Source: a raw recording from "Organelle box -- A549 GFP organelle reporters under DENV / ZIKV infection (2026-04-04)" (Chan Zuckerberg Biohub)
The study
Live A549 human lung adenocarcinoma cells, each well carrying one GFP-tagged organelle marker, are imaged in 3D every 6 h on a spinning-disk confocal, uninfected or infected with Dengue or Zika virus. With this marker there are 18 fields in two wells per condition.

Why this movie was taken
It is one field of Zika well B6 in a systematic collection comparing organelles across conditions; it was not chosen for what it shows. Left panel: GFP-GOLGA2, marking the Golgi apparatus, as a maximum projection that may not span the cells' whole depth (gamma 0.7, fixed contrast; the brightest parts can saturate). Right panel: label-free phase of the same field, one plane, reconstructed from brightfield. 0.352 µm per pixel. Five frames, at 0, 6, 12, 18 and 24 h after the first; filming began a few hours after virus was added, exact delay and dose not given. No channel reports which cells are infected. Cells can move, divide or detach unseen between frames. Bleaching, drift and focus are uncorrected. Fields of one well may overlap and are not independent replicates.

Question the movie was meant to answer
Do the form, position or brightness of the Golgi marker, or the cells' number and appearance, change over 24 h in a Zika-infected well, and does any change differ from uninfected and Dengue wells?

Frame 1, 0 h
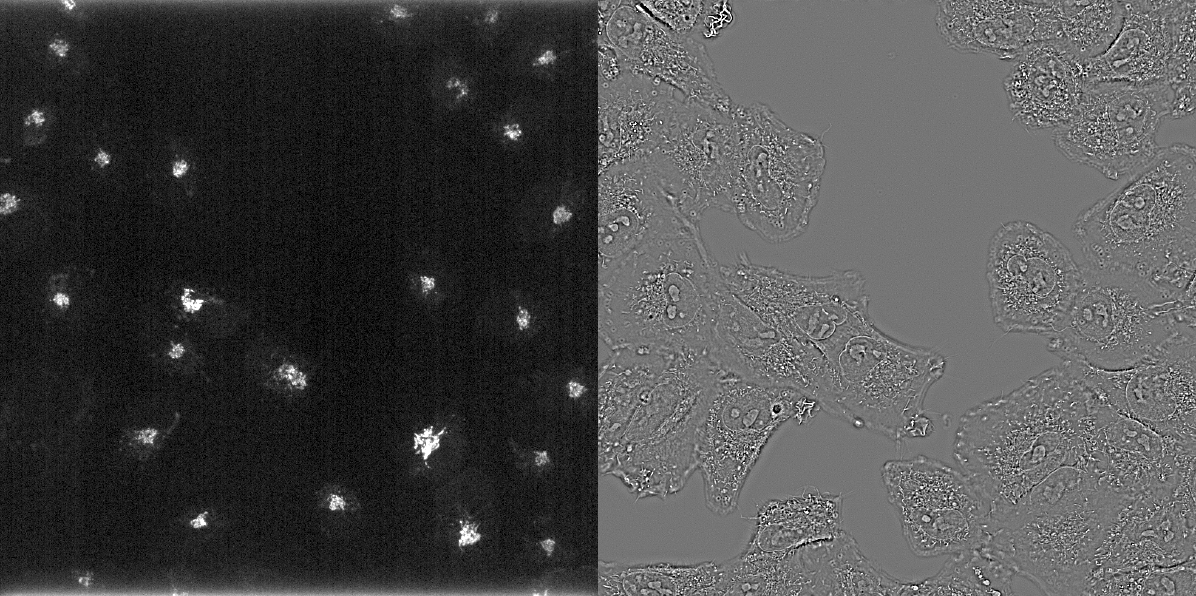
These A549 cells are spread, adherent epithelial cells, and most keep their Golgi gathered as a single compact cluster, roughly 5-10 µm across, consistent with an intact ribbon. GOLGA2 (GM130) is a cis-Golgi matrix protein. In other work it helps tether vesicles arriving from the ER and supports ribbon linking, while dynein draws the stacks along microtubules toward the centrosome, usually beside the nucleus.

The experiment asks whether Zika disturbs this arrangement. Flaviviruses replicate on remodelled ER membranes, and new virions pass through the Golgi, where furin cleaves prM late in the pathway, so infection could load, scatter or reshape the organelle.

At this point, a few hours after virus was added, I see no widespread Golgi dispersal. Close up, the clusters are knotted tubules and puncta; some are tight, while others are looser with short projections or scattered spots, a range that healthy cells can also show. Marker brightness differs greatly between cells, probably through unequal expression or depth. The cells form flat islands around open substrate, with clear nuclei, nucleoli and granular cytoplasm; only a few small, blebbed bodies hint at dying cells or debris. Nothing here reveals which cells are infected, so this is an early reference state, not a pre-infection baseline.

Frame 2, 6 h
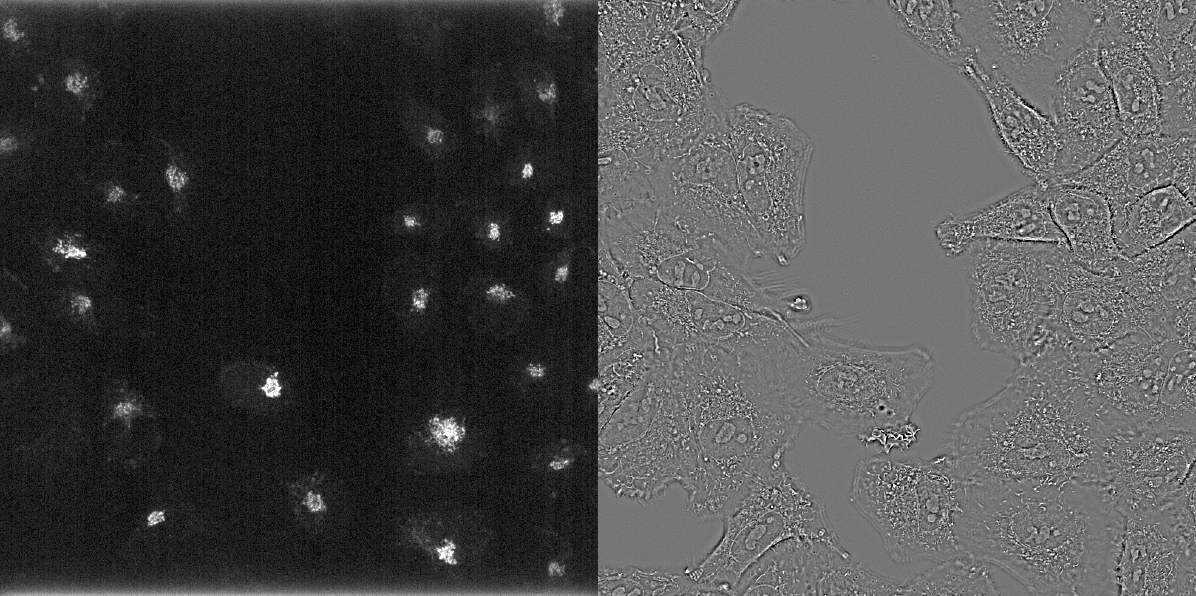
The cells have kept their Golgi gathered while rearranging their island edges. Most GOLGA2 signal still sits in one cluster per cell, so I see no field-wide dispersal. The ribbon is being remodelled, though: in the large, strongly labelled cell facing the gap, probably the same cell at both times, the dense clump with stubby arms has become a rounder, more open meshwork, roughly 12 to 14 µm across. Changed microtubule organisation, cargo load or orientation could do this; infection is only one possibility, and a nearby cell has a tight, bright cluster.

The cells are also motile. Across the gap, two elongated cells now reach into open substrate, one with a ruffled tip, and fine strands, probably retraction fibres, mark where others pulled back. Compact cells with small, bright Golgi have appeared among the spread ones there; they may have divided or moved in, as no mitosis was caught. Cells show no widespread rounding or loss, so any Zika damage is not yet apparent.

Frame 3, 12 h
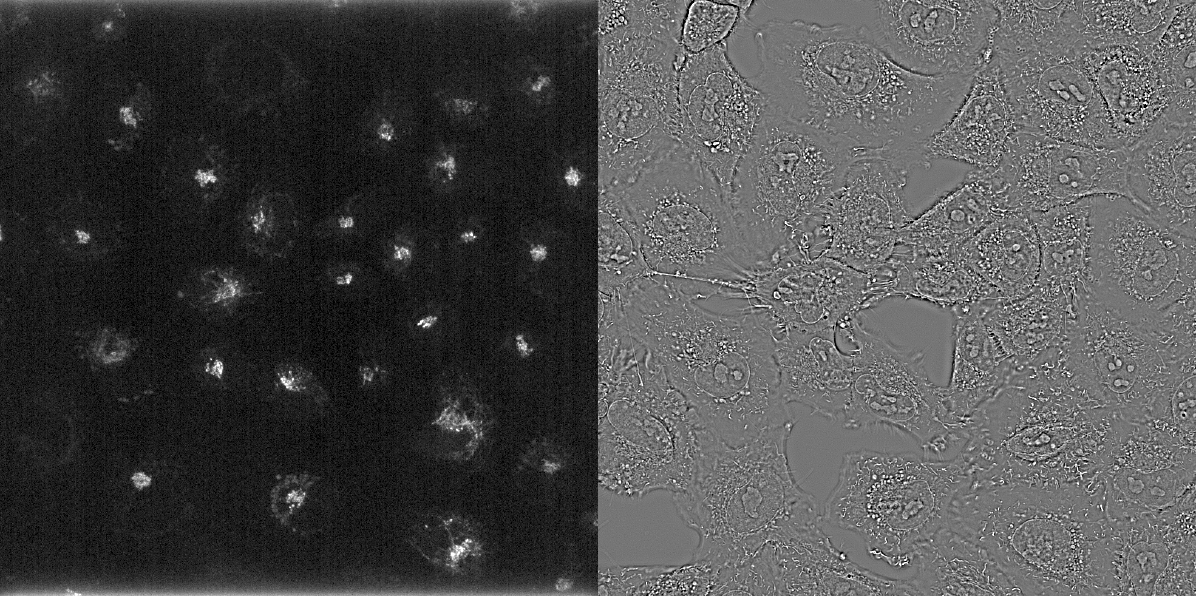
The Golgi ribbon is loosening in a subset of cells while the sheet closes its gap. In the large cell followed earlier, probably the same one, the rounded meshwork has opened into a wider, dimmer network, about 18 to 20 µm across, with strands curving away from a central core. Several other cells now show GOLGA2 strands or spots around a remaining cluster. In at least two, these surround or border a rounded granular area beside the nucleus rather than the nucleus itself; one is rimmed by phase-dense granules. Many neighbours stay tight, so the change is uneven, and a core usually persists, so this is not complete dispersal.

Weaker ribbon linking or altered microtubule pull could spread the stacks. Zika could also displace them, because in infected HeLa cells it gathers ER into a compartment beside the nucleus [PMC10754076]. Migration, spreading or G2 ribbon unlinking are alternatives, and a different projected depth may contribute. The frames cannot separate these.

Cells from both sides have advanced and met, leaving only small pockets of open substrate; one trails a long process. This active closure, without widespread rounding or loss, argues against general cell damage so far.

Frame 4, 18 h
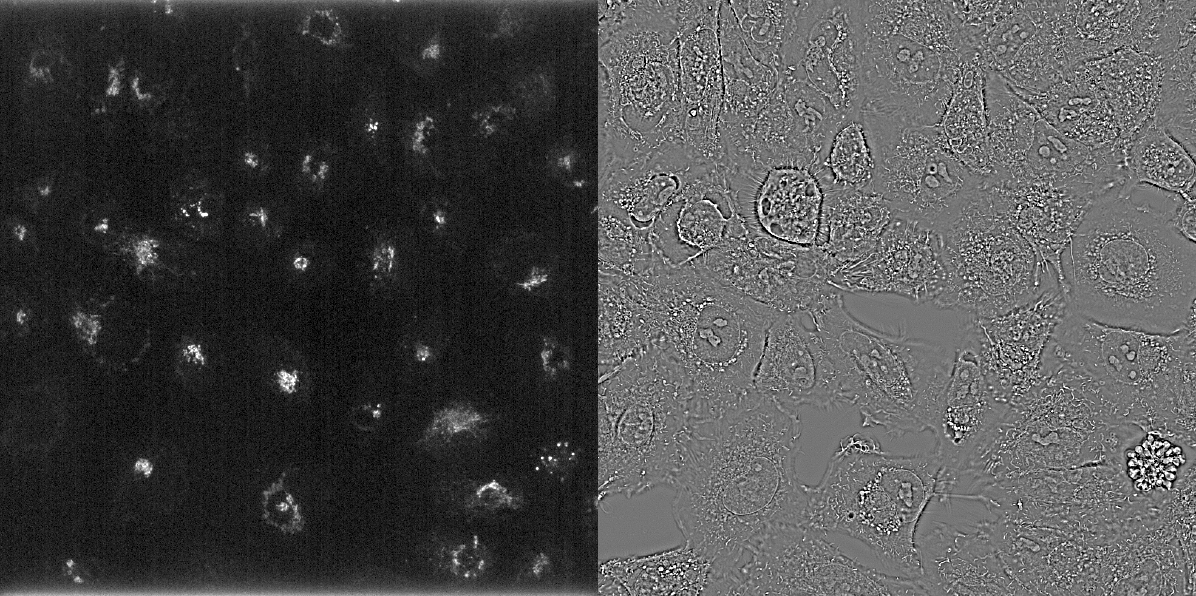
The Golgi is reorganising beside the nucleus in many living cells. About half of the GOLGA2 patterns are now ring-like, arced or in paired strips, against roughly a third at 12 h. In the clearest cells they enclose or flank a rounded granular area, about 10 µm wide, next to the nucleus; in one cell this area indents the nucleus. The stacks may be pushed outward by something occupying the usual Golgi zone. In HeLa cells Zika gathers ER into such a perinuclear compartment, rising steeply from about 16 h [PMC10754076], so a viral compartment is a reasonable guess, but neither ER nor virus is labelled here. Other cells keep tight clusters.

At least one cell is dying. Within the spread sheet it has collapsed into blebs, its GOLGA2 split into separate bright puncta, a pattern typical of apoptosis. In other work caspases cleave several golgins [PMC4635215], so this breakup may follow death rather than cause it, and Zika is not the only possible trigger.

A second cell has rounded up, leaving fine retraction fibres, with GOLGA2 in a broken arc of bright blobs and clear pockets along its edge. Mitotic entry or early death could explain this; no chromosomes are resolved. Two compact neighbours also have clear crescents at their margins, either gaps or vacuoles. Most cells remain spread, and the upper gaps have filled, though central pockets stay open.

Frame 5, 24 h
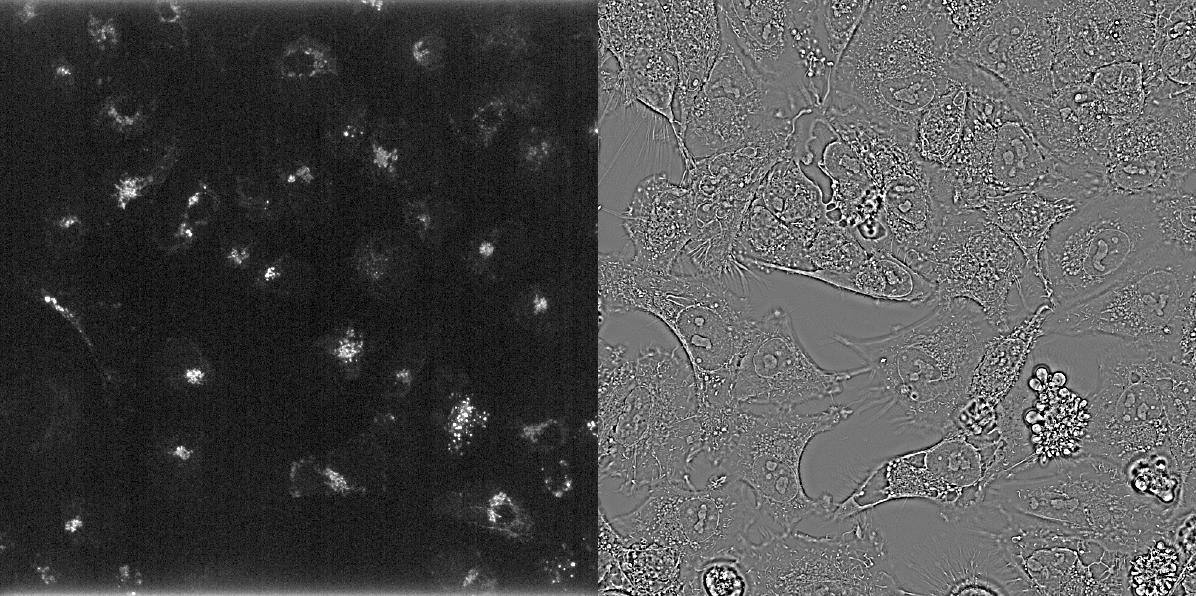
Cell death is spreading to a few more cells, while most neighbours keep a gathered Golgi. Low in the island, a cell that was spread at 18 h, with a broad GOLGA2 patch, has collapsed into blebs, its Golgi now separate bright puncta. That repeats the apoptosis-like pattern seen earlier, but six-hour sampling hides whether breakup or collapse came first. Other shrunken or blebbed bodies lie nearby, at least two of them also with punctate GOLGA2, and more debris sits among the upper cells.

Among attached cells, rings and arcs beside the nucleus persist but are no more common than at 18 h, so the Golgi change has not become general dispersal.

The cell that had rounded up at 18 h may have divided: near its site, two attached cells sit side by side, each with a small bright cluster, as expected when daughters rebuild their ribbons. Crowded neighbours have shifted in six hours, so these could be other cells and its fate stays uncertain.

The sheet has also loosened. The central pockets have widened and retraction fibres mark withdrawn edges, reversing some closure. One Golgi is drawn out along a stretched cell margin, probably by shape change. Zika damage fits the rising death, but no signal here shows which cells are infected.

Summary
These A549 cells build their Golgi from linked stacks gathered beside the nucleus by microtubule motors, and they remodel it as they move, divide or die. At 0 h most cells held one compact GOLGA2 cluster, 5-10 µm across. By 6 h clusters remained gathered while cells pushed into the gap. At 12 h the sheets met, and some ribbons had opened into looser networks or arcs. At 18 h about half were ring-like, arced or in strips, and the clearest enclosed or flanked a rounded granular area beside the nucleus, not the nucleus itself. One cell had then collapsed into blebs with its Golgi in puncta, and another had rounded up; it may have divided by 24 h. By 24 h more cells were blebbed or rounded, and the sheet had partly retracted around its central pockets. Even so, most cells remained spread with a Golgi still near the nucleus. Rough cluster counts rose from the mid-twenties to the high thirties, through division, immigration or both. Breakup into widely separate puncta was seen mainly in blebbed cells. Zika could contribute, but infection status is unknown.

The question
Within this field, Golgi form changes. By a rough measure, ring-like patterns rise from about 10% of Golgi at 0 h to 31% at 12 h and 48% at 18 h, then 33% at 24 h. Position stays beside the nucleus, so general dispersal is not seen. Median signal per cluster falls by about a third while the field's total stays nearly level; sharing among more cells, bleaching, depth and saturation limit that reading. Cell number appears to rise while dying cells become more frequent, clearest at 24 h.

A few other fields give a first comparison. Two more Zika fields, one from another well, show the same rise, to 43-59% ring-like at 18-24 h, and also blebbed cells. Two uninfected fields stay between 11% and 30% with no steady trend. One Dengue field reaches 38% at 18 h but 21% at 24 h, with some blebbed cells. A Zika-associated change is therefore suggested against uninfected cells, while a difference from Dengue is unsettled. So few fields and wells, with unequal cell density, cannot prove either.

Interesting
1. The large, bright cell followed from 0 h is probably the one that collapses by 24 h. Its clump opened into a meshwork (6 h), a wide network of 18-20 µm (12 h), a broad patch (18 h) and then puncta. Golgi loosening may therefore precede death by hours. I am moderately sure of its identity, but not of the cause. Imaging every 10 minutes with caspase and infection reporters, with and without caspase inhibition, would test the order.

2. One lower cell has a GOLGA2 ring around a central spot at 12 and 18 h. The ring follows phase-dense granules bounding a rounded area that sits beside the nucleus and, at 18 h, indents it, so the nucleus is not what the ring encloses. Zika gathers ER into a perinuclear compartment in HeLa cells from about 16 h after infection [PMC10754076], which could displace stacks this way; a centrosomal organelle cluster could look similar. The ring's place is clear and its meaning is a guess. Staining dsRNA, NS3, an ER marker and γ-tubulin would distinguish these.

3. At 24 h one Golgi is a thin strand along a stretched cell margin, perhaps drawn out by tension or microtubules. Thin strands also occur in an uninfected field, so this need not involve virus. I am sure of its shape only. Imaging tubulin and actin while lowering contractility would test this.

